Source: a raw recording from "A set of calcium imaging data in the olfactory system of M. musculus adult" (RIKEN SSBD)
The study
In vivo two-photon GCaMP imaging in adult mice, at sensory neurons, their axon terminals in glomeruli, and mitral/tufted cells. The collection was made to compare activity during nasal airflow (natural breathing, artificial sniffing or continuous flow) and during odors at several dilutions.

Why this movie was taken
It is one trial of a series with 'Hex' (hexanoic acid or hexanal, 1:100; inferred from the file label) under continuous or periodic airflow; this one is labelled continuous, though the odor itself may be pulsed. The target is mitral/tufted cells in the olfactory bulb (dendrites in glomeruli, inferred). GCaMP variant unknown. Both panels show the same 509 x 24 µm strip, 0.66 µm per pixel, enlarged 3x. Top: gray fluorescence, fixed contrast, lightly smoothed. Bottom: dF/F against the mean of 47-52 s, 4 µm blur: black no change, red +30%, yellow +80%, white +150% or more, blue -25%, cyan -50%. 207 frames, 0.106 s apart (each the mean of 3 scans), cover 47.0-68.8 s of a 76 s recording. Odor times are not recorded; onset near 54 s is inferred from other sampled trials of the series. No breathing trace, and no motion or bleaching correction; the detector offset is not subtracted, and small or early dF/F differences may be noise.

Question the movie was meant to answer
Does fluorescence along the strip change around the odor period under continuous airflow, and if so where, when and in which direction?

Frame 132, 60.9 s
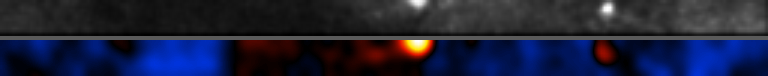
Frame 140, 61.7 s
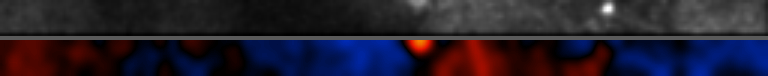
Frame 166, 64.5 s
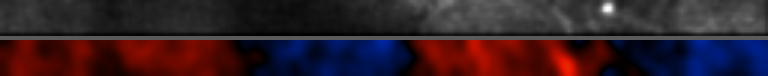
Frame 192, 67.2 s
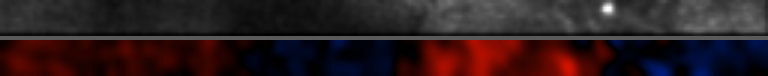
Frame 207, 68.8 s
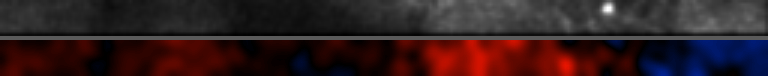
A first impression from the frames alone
Step from suppression to a streaked elevation that lasts to the end of the movie. Seen: lowered through the waves, it jumps above baseline at 61.0-61.2 s and stays there for more than seven seconds, with the same fixed streaks. Known: inhibitory rebound is usually brief, and offset responses occur in the bulb. Inference: this could be a long odor-offset response, lasting disinhibition, or persistent activity in dendrites that were not excited by the odor. A step that fast, streaky and without decay also fits a lasting focal shift, even though the earlier notes report the same reversal in other trials.

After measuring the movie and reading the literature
Odor-suppressed glomeruli overshoot for seconds after odor ends
In all four trials of one imaged field, a patch of mouse olfactory bulb that dims during an odor brightens above its resting level as the odor response ends and stays bright until the movie stops about seven seconds later, which most likely is an after-odor rebound of a kind already described, although a small change of focus was not ruled out by any marker.

First, what could not be tested: there is no calcium-independent marker, no depth stack, no sensory-terminal recording and no circuit manipulation. The cause is therefore inferred.

What is seen is firm. While the odor response lasts, the neuropil beyond the seam dims by about 16%. In the main movie it jumps between frames 133 and 134, a 22% change over two frames against at most 7% before odor, climbs to 26-29%, then declines slowly. The first reader was right about the reversal, the streaks and the length, wrong that it does not decay. All four trials show it, every post-odor block standing above all baseline blocks, with the same spatial map (correlation 0.85-0.96).

It is not special to this patch. Zones A, B and E also rise in 4 of 4 trials, including B, which the odor had excited. The most excited zone, C, falls below baseline, and suppressed zone F recovers without overshoot, both 4 of 4. Suppression is thus neither sufficient nor always required.

A lasting tissue shift is unlikely but not excluded. The patch moves by about 0.1 pixel, and injected shifts of 1-2 pixels change it by less than 3%. Neighbouring zones move in opposite directions. Against me, the bright spot stays broader and a nearby dendrite stays less sharp after odor in the two continuous trials, and the spot is saturated, so it cannot prove stable focus. In periodic trial 27 the dendrite's sharpness recovers and the patch still rises. Averaging three scans and blurring can smear a step but not make seconds of elevation; the excerpt hides the end.

In both periodic trials the patch follows the artificial sniff. Odor cuts that swing to about a quarter, and it returns afterwards. I first read the elevation as a pedestal added to an unchanged swing. A per-cycle bootstrap went against that: the swing also grows in 3 of 4 zone-trials. Gain, tonic drive and optical scaling are not separated.

The step follows by one frame the moment when C falls below baseline, in 4 of 4 trials. Release from odor-recruited inhibition fits, but receptor-neuron or intrinsic rebound would also follow odor offset.

The nearest paper, PMC13066794, already reports seconds-long inverted OFF responses in mouse M/T glomeruli, including rebound after suppression, and proposes release of inhibition. What remains new is an example under labelled artificial airflow, from one field. The source paper could not be read.

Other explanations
1. Lasting focal (z) shift as the main cause, about 8%. For: spot and dendrite changes above, y shifts of 0.3-0.6 px near the spot around offset, one streak becoming clearer, and the airflow-locked amplitude rising roughly with the mean, as brightness scaling would give. Against: the map repeats in 4/4, zones differ in sign, D's fine contrast is 0.042 before and 0.045 after, and dendrite contrast recovers in trial 27 (0.096 to 0.096) while D still rises there.
2. Blood-volume or brightness change as main cause, about 3%. For: slow decline. Against: 22% in two frames and opposite signs.
3. Changed airflow or residual odor after the valve switches, about 6%. For: D follows airflow. Against: F, the most airflow-modulated zone, does not rise. Stimulus and flow were not recorded.
4. Display, baseline or excerpt effect, about 1%. Averaging 3 scans and 4 µm blur can smear but not create a rise lasting seconds; the rise is in the gray panel, there is no z projection stated, and pre-odor baseline is flat. The excerpt does hide how the rise ends and whether 47-52 s follows an earlier stimulus. The offset not subtracted and display scaling make absolute dF/F uncertain, not the sign.
Within the real-calcium reading, rebound in sensory axons versus bulb circuits cannot be separated. B was excited and later rises, so suppression beforehand is not required in every zone.

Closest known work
Nearest: PMC13066794 (opened). Same: M/T dendrites in mouse glomeruli with GCaMP, inverted OFF responses lasting seconds, 'rebound excitation of glomeruli after suppression during odor presentations', and release from inhibition proposed. Differs: other odors; in the passages read I saw no artificial nasal airflow and no airflow-locked amplitude during rebound. What is left as new: only another example under labelled continuous and periodic airflow.
PMC4219419 (opened): mitral cells occasionally show off-responses; none in almost 1000 tufted-cell odor pairs. Differs: cell bodies.
PMC8127944 (opened): says inhibition induces rebound in tufted cells, allows a 1 s window; here about 7 s.
PMC3610170 (opened): sniff bursts can give apparent offset responses; here airflow is labelled as controlled.
PMC13116878 (opened in part): baseline glomerular activity partly airflow-driven; no rebound passage found.
PMC7335155 (opened): receptor-neuron antagonism and inhibitory responses; no offset rebound found.
PMC3761593, recalled as the 2013 'odor afterimage' paper, was not available.

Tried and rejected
An additive pedestal with unchanged airflow amplitude, which I first favoured: not supported, since amplitude also rises in 3 of 4 zone-trials. A 0.4 s gap between C falling below baseline and the D step, in my first draft: wrong, it is one frame in all four trials. In-plane motion: does not explain it. Duplicate frames: none. 'More suppression gives more rebound': inconsistent, although pixel maps in D and E correlate -0.38 to -0.63, possibly through shared normalization. Global brightening: rejected by C and F; the spot is saturated and not used as proof. 'Dendrites not excited by odor': too narrow, because B was excited. 'Without decay': rejected.

